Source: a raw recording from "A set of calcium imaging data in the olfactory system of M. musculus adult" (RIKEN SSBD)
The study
In vivo two-photon GCaMP imaging of sensory neurons, their axon terminals in glomeruli, and mitral/tufted (M/T) cells in adult mice, comparing activity during nasal airflow and during odors at several dilutions.

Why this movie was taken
It is one recording of that collection, not selected for what it shows. A tracheotomized mouse expresses GCaMP3 in M/T cells (probably dendrites in glomeruli). Artificial sniffing is inferred at one cycle per 0.6 s. Valeraldehyde 1:100 (inferred from a file label) is given for 12 s; onset near 55 s is inferred from other trials, not recorded. Both panels show the same 473 x 24 µm strip, 0.66 µm per displayed pixel. Top: fluorescence (gray). Bottom: dF/F against the 48-53 s mean, blurred by 4 µm: black no change, red/yellow/white increases (+30/+80/+150%), blue/cyan decreases (-25/-50%). The 257 frames, 0.109 s apart, each average 3 scans and cover 48.0-75.8 s of an 81 s recording. There is no motion or bleaching correction, and detector offset is not subtracted.

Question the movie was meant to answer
Does M/T-cell fluorescence change with the odor or the sniff cycle, and if so when, where and in which direction?

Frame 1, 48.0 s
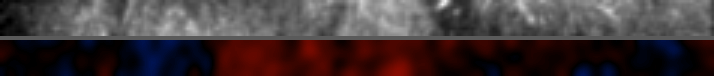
Mitral and tufted cells are the olfactory bulb's output neurons, and the diffuse, mottled GCaMP3 fluorescence here is probably their apical dendrites branching in a row of glomeruli. Each glomerulus gathers axons from sensory neurons sharing one odorant receptor. Those axons release glutamate onto the tufts, while periglomerular and other local interneurons inhibit them. The tufts meet as a nearly continuous neuropil, and the darker breaks between them could be blood vessels or unlabelled juxtaglomerular cells. GCaMP3 reports calcium entering through voltage-gated channels and glutamate receptors, so it follows spiking and synaptic drive with a lag of some hundred milliseconds.

Tracheotomy separates breathing from nasal airflow, so artificial sniffing sets when air, and later valeraldehyde, reaches the epithelium. Airflow alone can drive sensory neurons, in part mechanically, so the test is whether the odor adds to, reshapes or suppresses a sniff-locked rhythm.

The odor is not yet expected, and the dendrites are near baseline but not uniform: a stretch about 130 µm long, perhaps one or two glomeruli, sits modestly above its own mean, while a neighbouring stretch sits slightly below. Glomeruli at different phases of the sniff cycle would produce this, but so would spontaneous activity or small tissue movement, and one frame cannot separate them.

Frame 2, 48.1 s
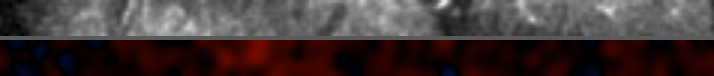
The mitral and tufted dendrites are changing glomerulus by glomerulus. The stretch that sat below its mean has risen to slightly above it. The raised stretch has split in two: the part beside the recovered one keeps its excess, about 8%, while its far part has faded from about 9% to 3%.

A burst of glutamate from sensory axons could lift calcium in a tenth of a second, so the recovery could be the start of a sniff-driven rise, while the fading part may be in a later, falling phase. A loss of about 6% of baseline in 0.1 s is not too fast for GCaMP3, which in heart cells decays in about 245 ms [PMC4630588]; the tufts would only need to have held a larger calcium signal just before. The fixed bright processes moved by no more than about 0.1 µm, so sideways tissue shift explains little of this, although a small shift in depth cannot be measured. Opposite changes in neighbouring stretches fit glomeruli at different sniff phases, but a rhythm would have to recur about every 0.6 s.

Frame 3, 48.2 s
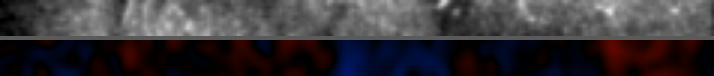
The mitral and tufted dendrites have not built one shared calcium rise; each stretch is following its own course. The excess in the raised stretch has dropped to about 2%, leaving patches near baseline, and the neuropil between it and the dark gap, about 65 µm long, has gone from about 9% above its mean to 5% below it in 0.2 s. Farther along, beyond the gap, another stretch of similar length has gone about 5% above its mean, while most of the strip stays close to baseline.

The end of one airflow-driven burst of glutamate release, with or without inhibition from interneurons, would let calcium fall like this in one glomerulus while another is still being excited. The change is small enough for GCaMP3 to follow. The landmarks beside the gap have not moved measurably, and the fall fills the whole stretch evenly instead of appearing at its edges, so sideways tissue movement is a poor explanation. Noise still sets the size of the weakest patches. The odor is still not expected.

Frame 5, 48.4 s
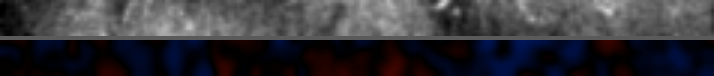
The mitral and tufted dendrites beside the dark gap are turning from a fall into a new rise. That stretch first sank further, to about 8% below its mean at 48.3 s, while much of the strip dipped weakly with it. About 0.1 s later it was slightly above baseline. Across the gap, the raised stretch lost most of its excess within about 0.2 s, and the neuropil nearer the gap is still about 4% below its mean.

Renewed glutamate release could explain the recovery, since calcium entry can reverse a fall as soon as the next burst arrives. The neuropil across the gap and the tufts at the other end have not yet turned, so the glomeruli are not simply moving together, which favours separate phases of one airflow rhythm over movement of the whole tissue. The bright processes by the gap keep their places, and photon noise probably accounts for the small patches. Less than one inferred sniff cycle has passed, so a rhythm cannot yet be tested; these swings, up to about 8%, show how large a change the odor must exceed.

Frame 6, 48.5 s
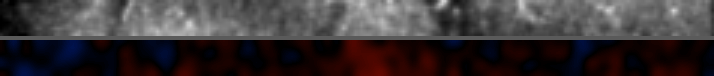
Most of the mitral and tufted dendrites have risen weakly above their means together. The largest excess, about 6%, is in the roughly 60 µm of neuropil beside the dark gap, the stretch that was lowest about 0.2 s ago. It was about 9% above its mean at 48.0 s, so it has swung down and back up in close to one inferred sniff cycle. Across the gap, the neuropil that had dipped is back slightly above baseline, while the tufts at the opposite end of the strip are slightly below.

A shared rise is what airflow would produce if it drove sensory axons in many glomeruli at once, and GCaMP3 can brighten this quickly. Landmarks moved by only about 0.1 µm, far too little sideways to change a whole stretch this much, so a calcium swing is now the better explanation, although depth movement is not measured. One cycle cannot prove a rhythm; the same stretch should fall within about 0.2-0.3 s and rise again near 49.1 s. Any response now would be to airflow, since odor is not expected until near 55 s.

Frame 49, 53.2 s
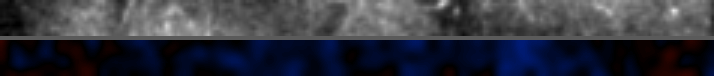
The mitral and tufted dendrites have kept a regular rhythm through almost eight cycles, well before any odor is expected. The neuropil beside the dark gap rises about 8% above and falls about 8% below its mean every 0.60 s. Other stretches follow at half that size or less: the roughly 80 µm stretch next to it trails by about 0.05 s, the tufts across the gap by about 0.1 s and the more distant 55 µm stretch by about 0.15 s. Their overall brightness and architecture are unchanged, so bleaching is not obvious.

The period matches the artificial sniff, so airflow probably drives sensory axons on each cycle; in rodents airflow alone excites about half of all glomeruli at the level of these axons [PMC13116878]. The present weak dip is one phase of this rhythm, and its staggered fall is the lag between glomeruli. Repeat trials in this field show the same period and the same order of lags. Landmarks move by only about 0.1-0.2 µm, and the rhythm fills each stretch evenly and changes size and phase at its borders, so movement is a minor contributor. No sniff trace was recorded, so the lock remains inferred. Odor is not expected for about 2 s.

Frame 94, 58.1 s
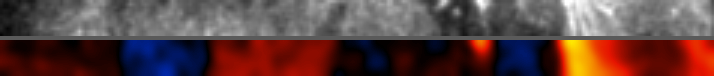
The mitral and tufted cells have entered a spatially selective response, probably to valeraldehyde. It began at about 55.0 s: within 0.3 s the parallel processes beyond the dark gap, probably dendrites, climbed almost 60% above baseline, and the separate 80 µm stretch rose by nearly 40%. The tufts beyond the processes and a small process beside the gap rose too, and the far tufts at the other end brightened weakly, by about 10%.

Two stretches, about 55 and 30 µm long, lie only 5-8% below baseline and had already drifted slightly down before onset. The clearer change is that they have nearly lost the sniff rhythm they carried before, while the neuropil beside the gap keeps cycling. Odor-driven glutamate would raise calcium in the excited glomeruli, while interneuron inhibition probably removes the airflow-driven peaks in the suppressed ones. Stable borders between opposite changes make movement a poor explanation.

The excited stretches pulse every 0.6 s on top of their excess, the 80 µm stretch falling from about 40% to 20% between peaks. The latest crest was at 57.7 s, with about 80% in the parallel processes; they fell to about 60% by 57.9 s and have begun to recover. Sniffs therefore probably modulate the odor response as well as the baseline.

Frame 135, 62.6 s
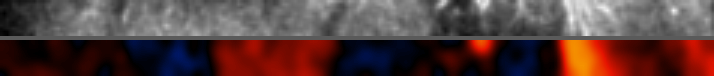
The mitral and tufted cells are sustaining their odor-period response more than 4 s later, but it is weakening. Averaged over whole cycles, the parallel processes beyond the dark gap have gone from nearly 70% to about 50% above baseline, and the tufts beyond them have also lost part of their excess. The 80 µm stretch has lost proportionally more, from about 21% to 13%, and the small process beside the gap remains raised. The decline differs between glomeruli, and the nonresponding neuropil keeps its mean, so uniform bleaching is a poor explanation. If valeraldehyde is still flowing, sensory-neuron adaptation or inhibition of their terminals probably reduces glutamate release.

The two suppressed stretches keep their places at about 6% below baseline, the longer one only slightly eased, and their sniff rhythm is still small, which fits lasting inhibition.

The excited processes and the 80 µm stretch both dip around 62.1-62.2 s and recover by 62.4 s, one turn of a 0.6 s rhythm that has continued throughout. The nonresponding neuropil does the same about 0.05 s earlier, because it is also driven by airflow. This shared timing is therefore probably the sniff itself. The odor has enlarged the rhythm in the excited glomeruli, to more than twice its earlier size in the 80 µm stretch.

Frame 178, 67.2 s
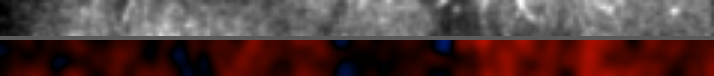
The mitral and tufted cells are leaving their odor-period pattern, close to 67 s, when a 12 s valeraldehyde pulse would end. Until then the response had kept declining: the parallel processes averaged about 38% above baseline over the last cycles and the 80 µm stretch about 8%. At 66.7 s the pattern was still intact; then the parallel processes fell from about 46% to 16% within half a second, without the next sniff peak. The small process beside the gap no longer stands out. Less glutamate from sensory axons would produce this decline, at a speed plausible for GCaMP3.

The shorter suppressed stretch, beside the parallel processes, stayed low until 66.9 s, then crossed baseline between 67.0 and 67.1 s and is now about 14% above it. The longer one has also crossed, to about 3%. The overshoot suggests rebound as interneuron inhibition lifts, helped by returning airflow-driven input. A curved process in the rebounding stretch brightened too, without measurable sideways shift, so probably from calcium.

The nonresponding neuropil dipped at 66.9 s and recovered on its usual 0.6 s rhythm, so the sniffing apparently continued as the odor ended. The tufts beyond the processes also surged once to about 30% near 63.1 s, apart from this rhythm; the cause is unknown.

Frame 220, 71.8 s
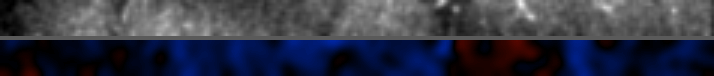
The mitral and tufted cells have left the odor pattern, and the glomeruli that valeraldehyde suppressed have overshot. Both suppressed stretches rebounded. The roughly 70 µm of neuropil between the dark gap and the parallel processes, which includes the shorter one, peaked at about 20% above baseline around 68.5-69.2 s; the longer one reached about 17% by 69.7 s. Both regained their 0.6 s rhythm at once. The longer stretch lost its excess by about 71.2 s, whereas the shorter one still pulses from about 1% at 71.1 s to 18% at 71.5-71.6 s and back to 3%.

Airflow-driven glutamate, acting on tufts released from inhibition, could produce this. In the same bulb layer, some odor-inhibited juxtaglomerular neurons also fired above their earlier rate when an odor ended [PMC3578271]. All repeat trials in this field show both rebounds, so they follow the odor and are not chance fluctuations.

The parallel processes that led the excitation crossed baseline at about 68 s and now sit about 7% below it. Sensory adaptation or persisting inhibition could cause this; bleaching or a slow drift of the tissue may contribute. The 80 µm stretch lost its excess by about 68.1 s. The weak shared dip at 71.8 s is a trough of the sniff rhythm.

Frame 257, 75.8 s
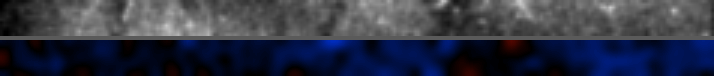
The mitral and tufted cells have settled back into the airflow rhythm, with no trace of the valeraldehyde excitation. The neuropil beside the dark gap, which barely responded to odor, climbs from about 10% below baseline at 75.3 s to 5% above it at 75.5 s, and is 7% below again by 75.8 s. That is the same swing, every 0.6 s, that it showed before the odor. Across the gap, the rebounding tufts peak slightly later, at 75.6-75.7 s, and return almost to baseline; their rebound has shrunk to about 3% on average.

The stagger, about 0.1 s, is the same as before the odor, as expected if airflow-driven glutamate reaches separate glomeruli at fixed sniff phases. A fall of this size in about 0.3 s is within reach of GCaMP3, and the landmarks do not move with it, so tissue movement need not be invoked. Sniff-locking remains an inference, because no sniff trace was recorded.

The parallel processes carry almost none of the rhythm and stay about 8% below baseline, some 8 s after the response collapsed. Neighbours that still rise above baseline argue against uniform bleaching and leave persisting inhibition or sensory adaptation possible. The undershoot varied from about 3% to 8% between repeat trials, so local bleaching or a slow focus drift could account for part of it.

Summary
Mitral and tufted cells receive glutamate from sensory axons in glomeruli, where interneurons can also inhibit them; GCaMP3 reports the resulting dendritic calcium with a lag. From 48 to 55 s the dendrites pulsed every 0.60 s, by about 8% either way in the neuropil beside the dark gap and less elsewhere, at lags fixed for each stretch. At about 55.0 s calcium rose steeply in the parallel processes beyond the gap, to about 80% above baseline at the peaks between 55.8 and 57.7 s, and then declined gradually to about 40%. A separate 80 µm stretch was also excited, while two other stretches sat 5-8% below baseline and nearly lost their rhythm, so the odor probably excited some glomeruli and suppressed others. The excitation collapsed between about 66.8 and 67.5 s, giving a response of about 12 s, the length of the valeraldehyde pulse. Both suppressed stretches then rebounded to about 17-22% at their peaks, and the parallel processes settled below baseline from about 68 s. By 75.8 s the airflow rhythm remained and the processes were still about 8% low.

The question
The movie answers the odor part clearly, although odor timing is inferred. Fluorescence rose in the parallel processes, neighbouring tufts and the 80 µm stretch from about 55.0 s, and fell modestly in two others. Three repeat trials in the same field show the same map, with onset at 55.1-55.2 s and collapse near 67 s. The sniff part is also answered, with one reservation. A 0.60 s rhythm runs before, during and after odor, strongest in the neuropil the odor hardly affected. The odor enlarged it in excited stretches (about 3% to 9% amplitude in the 80 µm stretch) and shrank it by half or more in suppressed ones. Period and order of lags recur in the repeats, and landmarks shift by only about 0.1 µm with the rhythm, so movement is a poor main cause. The match to the sniff is inferred from its period, because no sniff trace was recorded.

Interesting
First, both suppressed stretches rebounded at odor offset, the shorter one for at least 7 s and the longer for about 4 s. This recurs in all four trials, so I am confident of it, but less of its cause: rebound from interneuron inhibition, or airflow input returning to rested tufts. Odor-inhibited juxtaglomerular neurons can rebound in a similar way [PMC3578271]. Local GABA-receptor block, and odor pulses of different length, would test it.

Second, suppression shows more in the lost rhythm than in the small fall of the mean. The odor may therefore silence airflow-driven peaks, and work that looks only at means would underrate it. Imaging sensory terminals in the same glomeruli, with airflow stopped in some trials, would show whether the loss begins in the nose or in the bulb.

Third, the excited glomeruli adapted unequally: between the first and last two seconds of strong response, the 80 µm stretch lost about 70% of its excess and the parallel processes about 45%. The undershoot afterward ranged from about 3% to 8% across trials, so bleaching or focus drift may add to it. Habituation after 30 s of odor has been traced to the sensory neurons [PMC4585128]; imaging terminals and dendrites together, with blank trials, would test that here.

